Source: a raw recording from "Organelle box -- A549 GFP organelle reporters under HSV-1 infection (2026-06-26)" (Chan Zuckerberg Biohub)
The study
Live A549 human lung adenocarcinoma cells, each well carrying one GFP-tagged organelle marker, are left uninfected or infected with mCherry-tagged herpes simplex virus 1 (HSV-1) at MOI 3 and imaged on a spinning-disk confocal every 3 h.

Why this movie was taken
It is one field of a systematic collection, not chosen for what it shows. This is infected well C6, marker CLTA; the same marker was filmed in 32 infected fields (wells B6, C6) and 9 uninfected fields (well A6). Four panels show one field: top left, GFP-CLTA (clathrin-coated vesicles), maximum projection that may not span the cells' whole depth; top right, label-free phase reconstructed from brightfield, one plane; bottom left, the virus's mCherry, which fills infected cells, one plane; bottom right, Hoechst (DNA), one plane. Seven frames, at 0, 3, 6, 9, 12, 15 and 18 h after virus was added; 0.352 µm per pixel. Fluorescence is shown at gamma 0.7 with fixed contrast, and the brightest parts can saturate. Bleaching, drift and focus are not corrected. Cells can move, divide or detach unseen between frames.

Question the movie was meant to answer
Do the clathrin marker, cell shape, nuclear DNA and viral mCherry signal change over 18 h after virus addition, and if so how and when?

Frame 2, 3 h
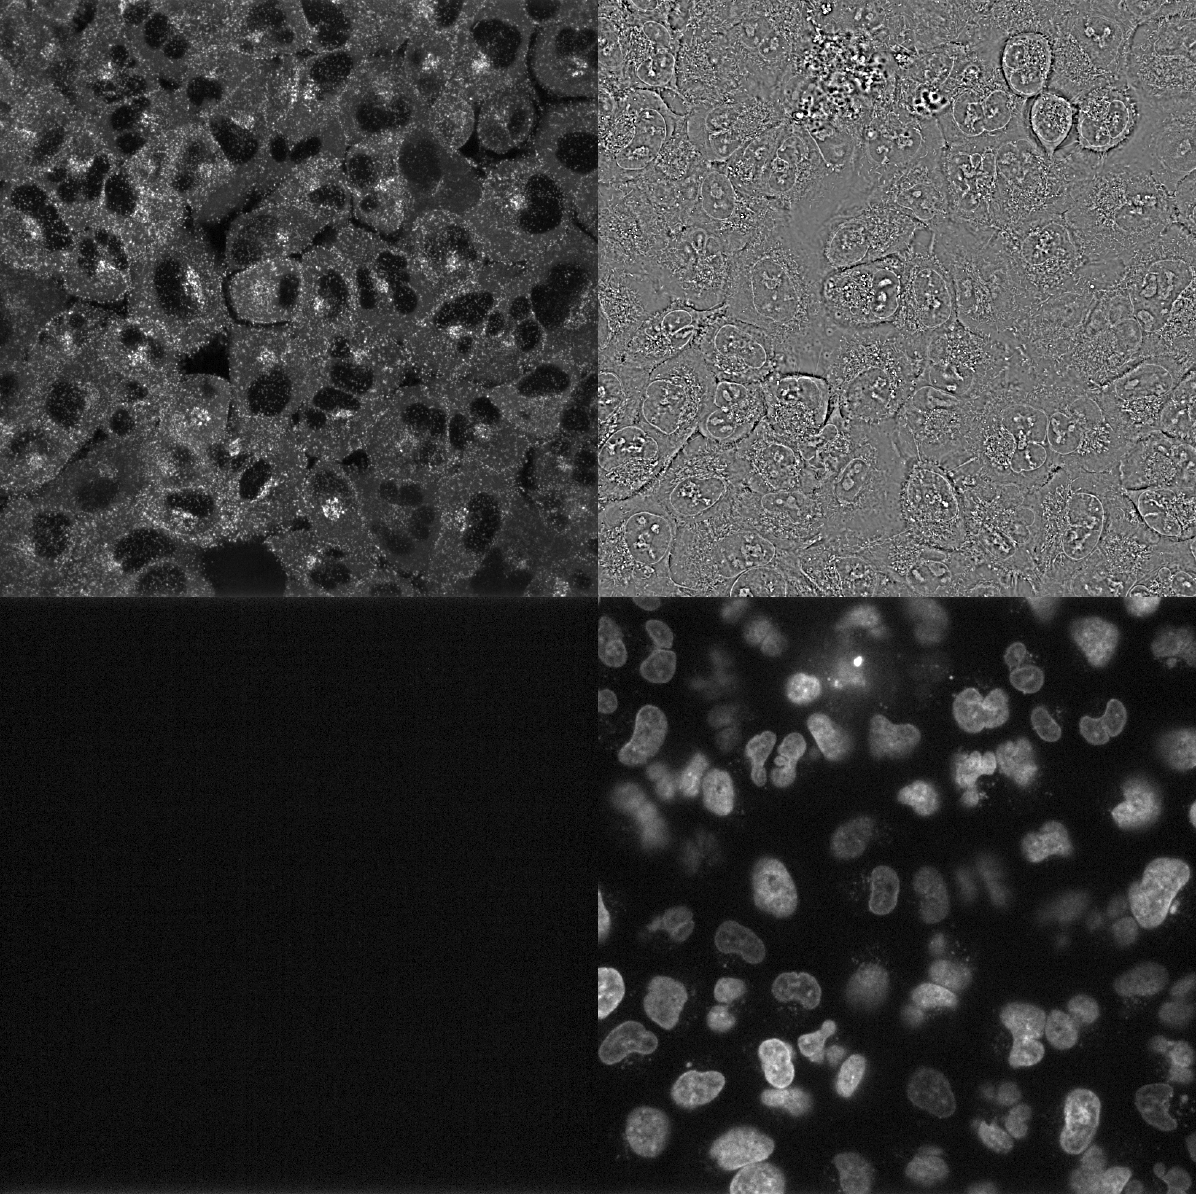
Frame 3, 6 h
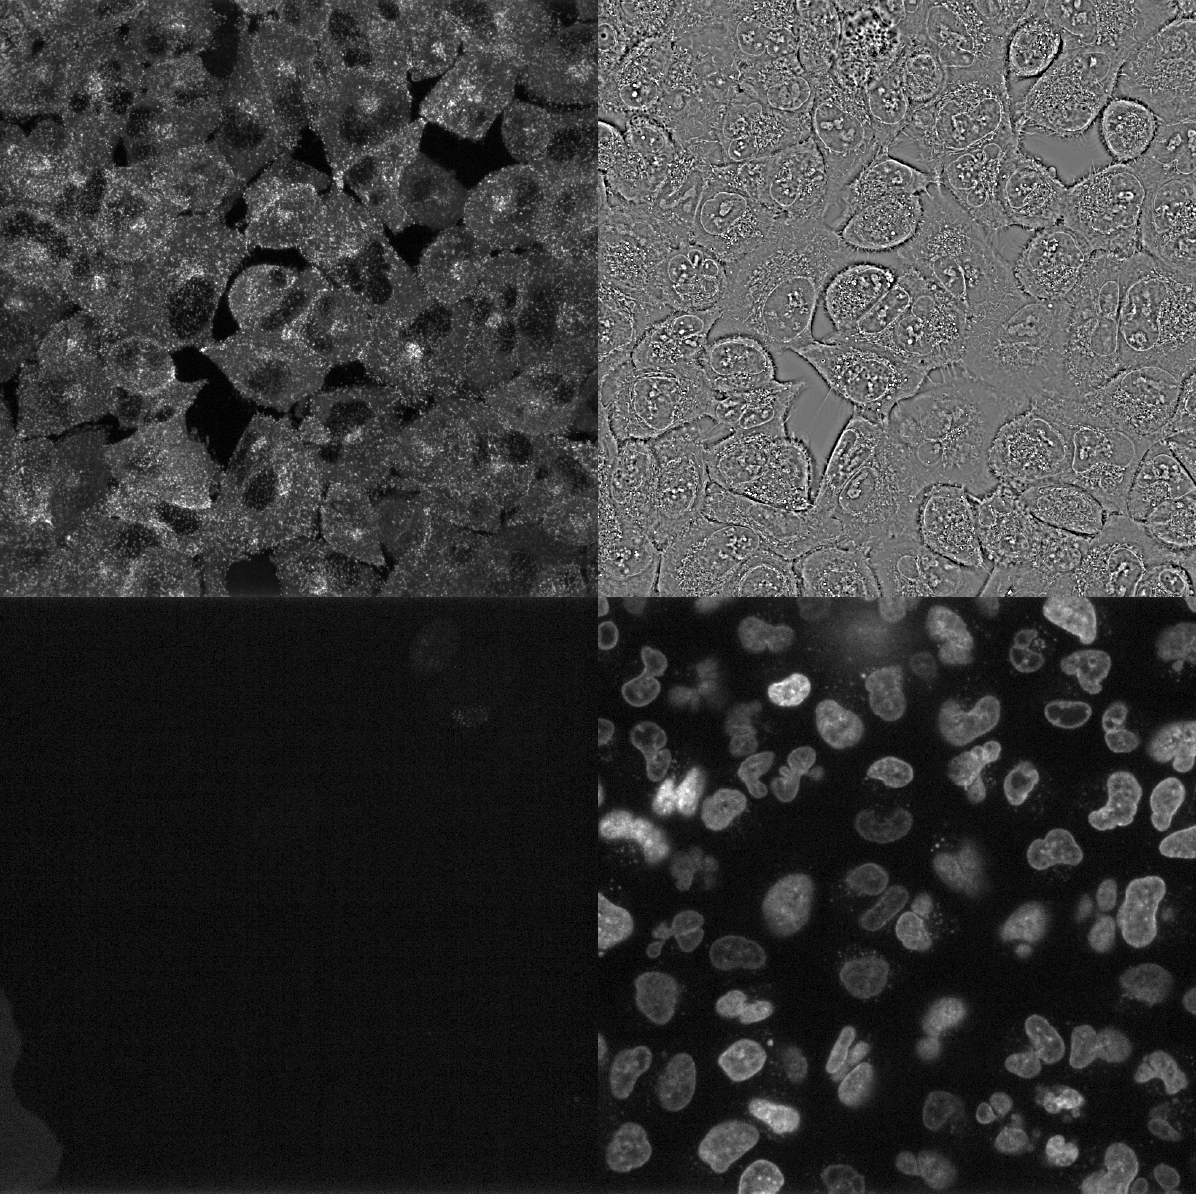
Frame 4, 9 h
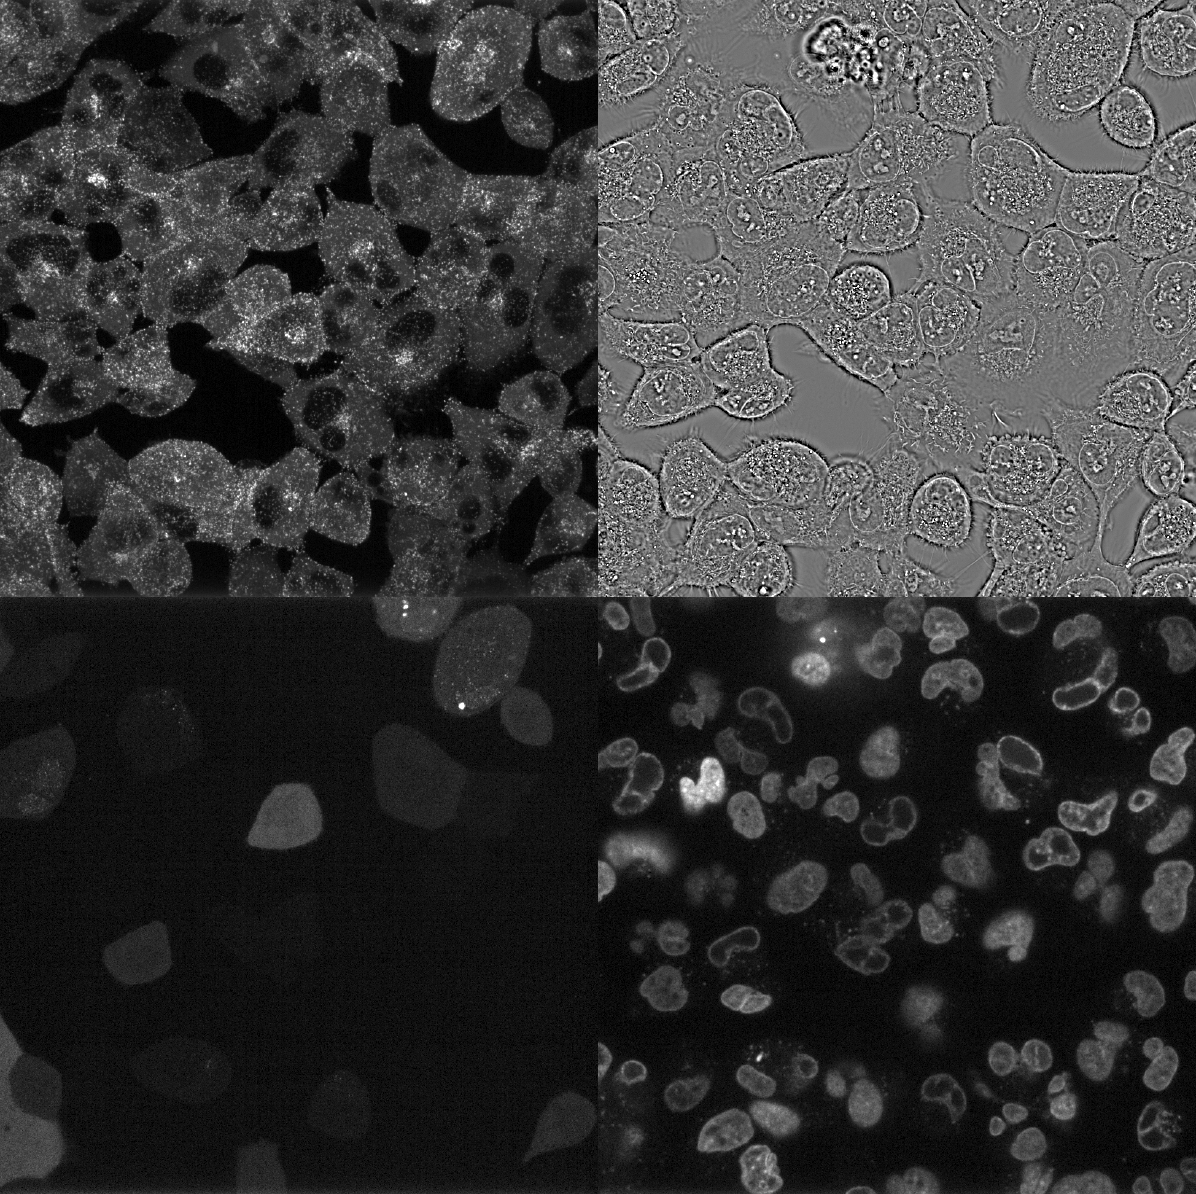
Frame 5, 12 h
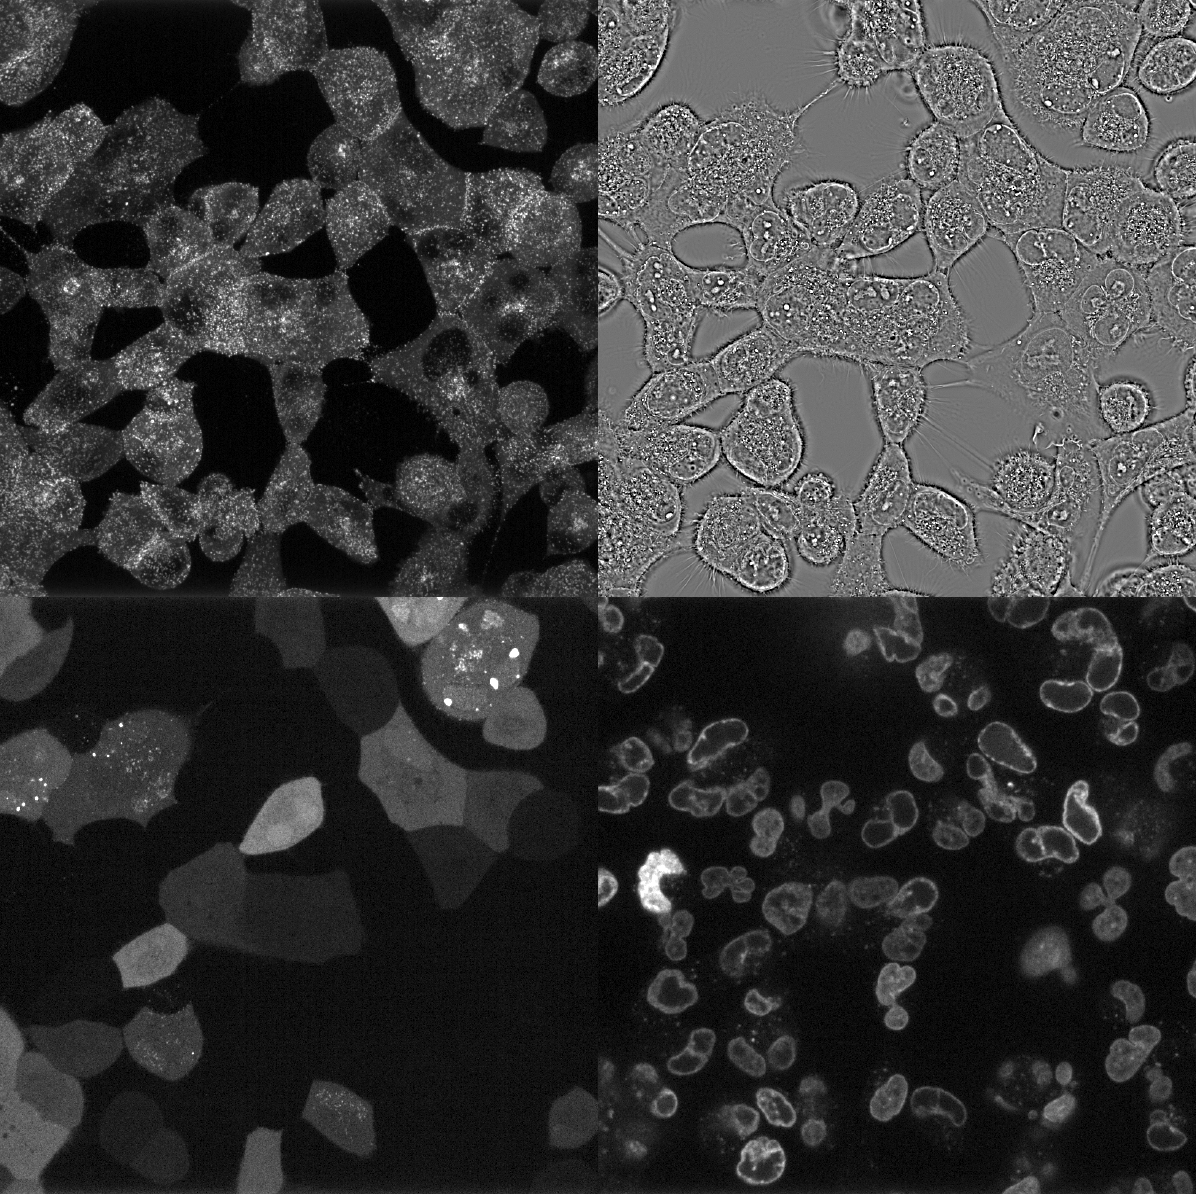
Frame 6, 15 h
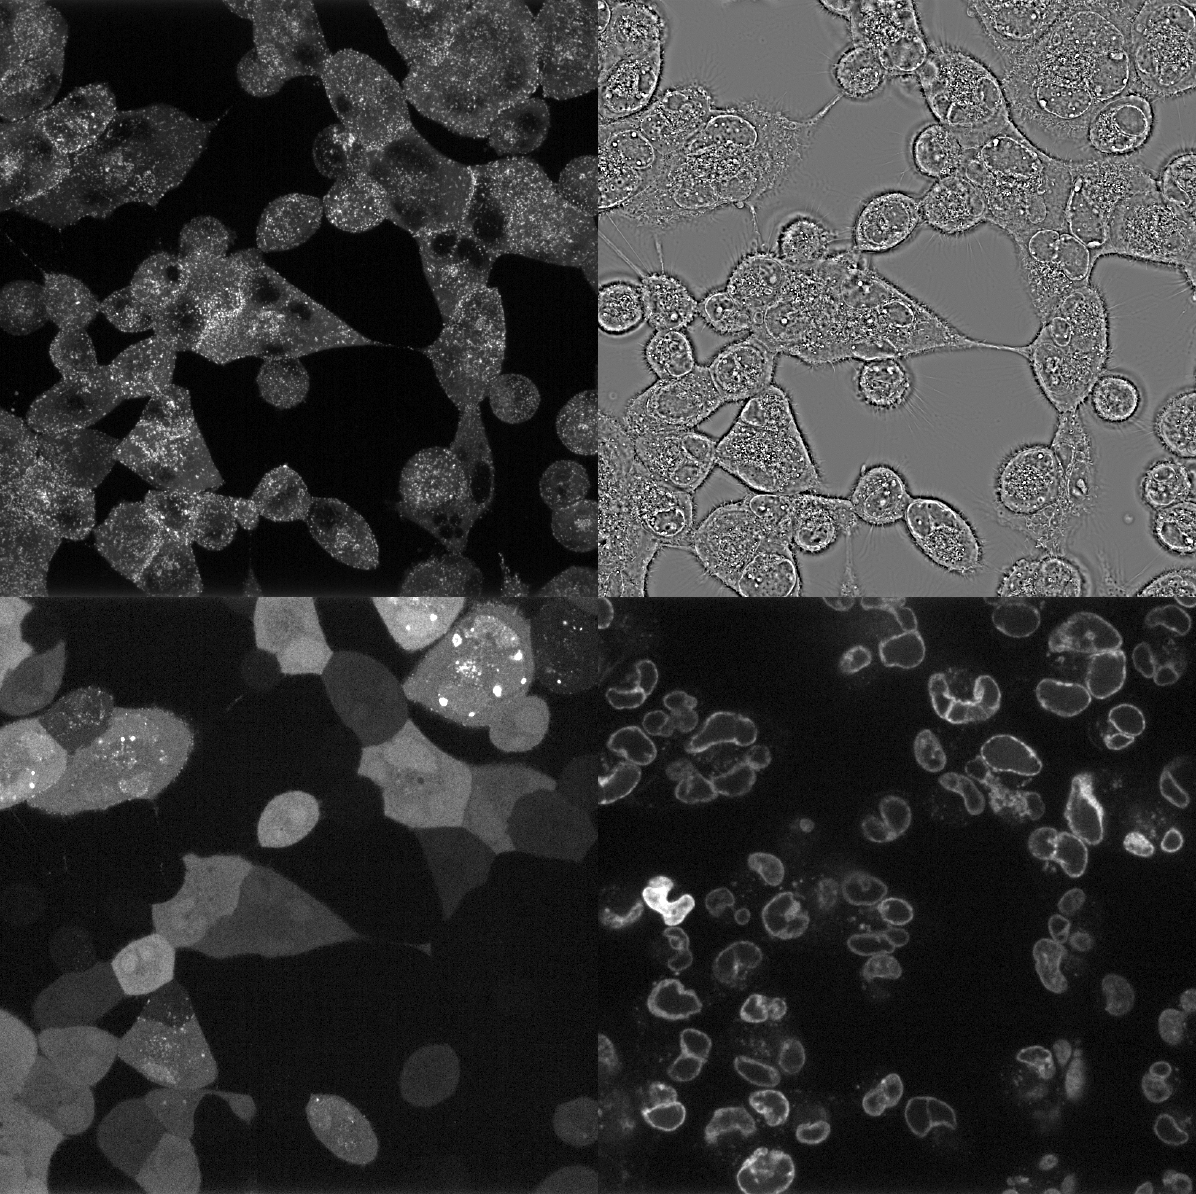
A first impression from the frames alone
Nuclei sharing one cytoplasm enter the hollow, granule-filled state at different times. Seen: at 9 h one nucleus is hollow and packed with mCherry granules while another in the same cell still has filled Hoechst; by 12 h more of its nuclei are rimmed. Established: replication compartments start from genomes delivered to individual nuclei and push chromatin aside. Inference: shared viral proteins do not synchronise the nuclei, so genome delivery or a nucleus-local switch may set the timing. One Hoechst plane could make a nucleus cut off-centre look filled.

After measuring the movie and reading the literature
Nuclei in one merged cell change separately
In one herpes-infected cell with several nuclei, one nucleus had lost its central DNA 3 to 6 hours before another; similar cells elsewhere show that this often follows merging of separate cells, but what sets each nucleus's timing was not tested.

The cause of the asynchrony cannot be tested here: there is one Hoechst plane every 3 h and no genome label. What can be tested is whether nuclei in one cell look out of step, and in the index cell they do.

As HSV-1 replicates, host chromatin is pushed to the nuclear edge (known; PMC6832731). In 1 index cell, one nucleus is hollow at 6 h (core/rim 0.31) while its sister is not (0.77). At 9 h one nucleus is hollow and another filled. At 12 h the laggard is at 0.72 against 0.36 and 0.36; by 15 h it matches the first nucleus. The lagging nuclei at 6 and 9 h have above-median edge sharpness, so blur is an unlikely cause. Cytoplasmic mCherry is similar throughout, with no visible boundary.

Elsewhere the evidence is weaker. Automatic calls find mixed cells in 16 of 50 cell-frames and all 3 other infected movies, but only 3 of 50 pass a strict two-sharp-edges rule and one of these is two cells, leaving 2. Hollow nuclei are 0-4% in two uninfected movies. Sister nuclei correlate at 0.11 (interval -0.09 to 0.31) across 76 pairs, and are mixed as often (28%) as matched unrelated nuclei (28%). The same nucleus correlates 0.27-0.83 after 3 h. This does not exclude modest synchrony, because focus and lobes add noise and sharper nuclei score hollower (rho -0.34).

The reader inferred that shared proteins fail to synchronise nuclei. But cells fuse during the movie. Tracing 15 mixed cells back by eye, 5 had discordant nuclei that appear to come from separate outlines, 3 enlarged with unclear origin, 4 showed no fusion, 2 were unclear and 1 was two cells. The 2 valid strict-focus cases are among the 4 without fusion. Fusion is therefore a documented route to mixed cells, not the explanation of all of them. For the index cell it is inferred from a rounded cell that was separate at 3 h. I put fusion at about 60%, a nucleus-local or delivery cause at 20%, and plane or lobe artefact at 15%.

The nearest opened paper, PMC5671993, shows onset differing by more than 3 h between separate cells, so fusion would be expected to yield out-of-step nuclei. What is left as new is only the description of this inside a syncytium. The record has no paper, and the searches found no report of sister-nucleus timing in HSV-1 syncytia, which does not prove absence. The observation stands for the index cell; its mechanism is open.

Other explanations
(a) Genome delivery or a nucleus-local switch within one already multinucleate cell (the reader's idea): about 20% as the main cause. For: 4 of 15 mixed cells show no fusion. Against: 5 of 15 do; no genome label, so untested.

(b) Single-plane, focus or lobe artefact: about 15% as the main cause overall, less for the index cell. For: sharper nuclei score hollower (rho -0.34); only 3 of 50 cell-frames, 2 after the mCherry check, pass the strict rule; sister correlation falls to 0.02 in 20 sharp pairs, too few to decide. Several calls (#1, #4) may be lobes of one nucleus. Against, for the index cell: N2 at 6 h and the upper nucleus at 9 h have above-median edge sharpness.

(c) Separate cells of similar mCherry counted as one: about 5% for the index cell (no boundary, equal cytoplasmic mCherry). It does occur among automatic calls: #7 wholly, and one nucleus of #3.

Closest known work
Nearest: PMC5671993 (opened in passages). mCherry HSV-1 time-lapse; expression onset differs by more than 3 h between cells at MOI 5, and the authors place the main source of variation within the host nucleus. Same: asynchrony on this time scale, which would seed out-of-step nuclei on fusion. Differs: separate cells. Left as new: only the description of out-of-step sister nuclei inside one HSV-1 syncytium.

PMC6832731 (opened in passages): gradual HSV-1 chromatin marginalisation as compartments grow. Same: the hollow state. Differs: sister nuclei not found in the passages read.

PMC6546242 (opened in passages): few incoming genomes start replication and compartments stay distinct; concerns one nucleus.

PMC8708767 (opened in passages): CMV syncytia counted in fibroblasts; no nuclear timing in the passages read.

PMC13556964 (opened in passages): review of syncytium-forming HSV-1; nuclear synchrony not found in the passages read.

PMC12064042 (opened; only the abstract passage came back): in HIV-driven fusion, nuclei from infected T cells stay transcriptionally active. Differs: retrovirus.

PMC7767094 (not opened; search abstract only): infected cells fuse with uninfected neighbours.

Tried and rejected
Membrane between index nuclei: not supported. Drift: too small. Splicing or repeated frames: none seen in the frames viewed.
mCherry as a stage clock: rejected; it does not predict core/rim (rho -0.09, p 0.12). This also weakens mCherry matching as a control for stage.
Neighbours of unequal mCherry are no more discordant than same-cell pairs (0.49 vs 0.48; mixed 26% vs 28%).
Fusion as the single explanation of every mixed cell: rejected by the trace-back (5 of 15 clear, 4 of 15 none seen).
Earlier edge-width doubt about the 9 h upper nucleus: largely answered by the sharpness rank.
Processing: Hoechst and mCherry are single planes, so no projection or averaging created the contrast between nuclei, but a single plane can miss the core of a tilted or lobed nucleus. GFP is a maximum projection and could hide a membrane between overlapping cells; the one-plane mCherry argues against that here. Gamma was inverted; saturation and the unknown black point limit exact ratios. The seven-frame excerpt cannot resolve order within 3 h.

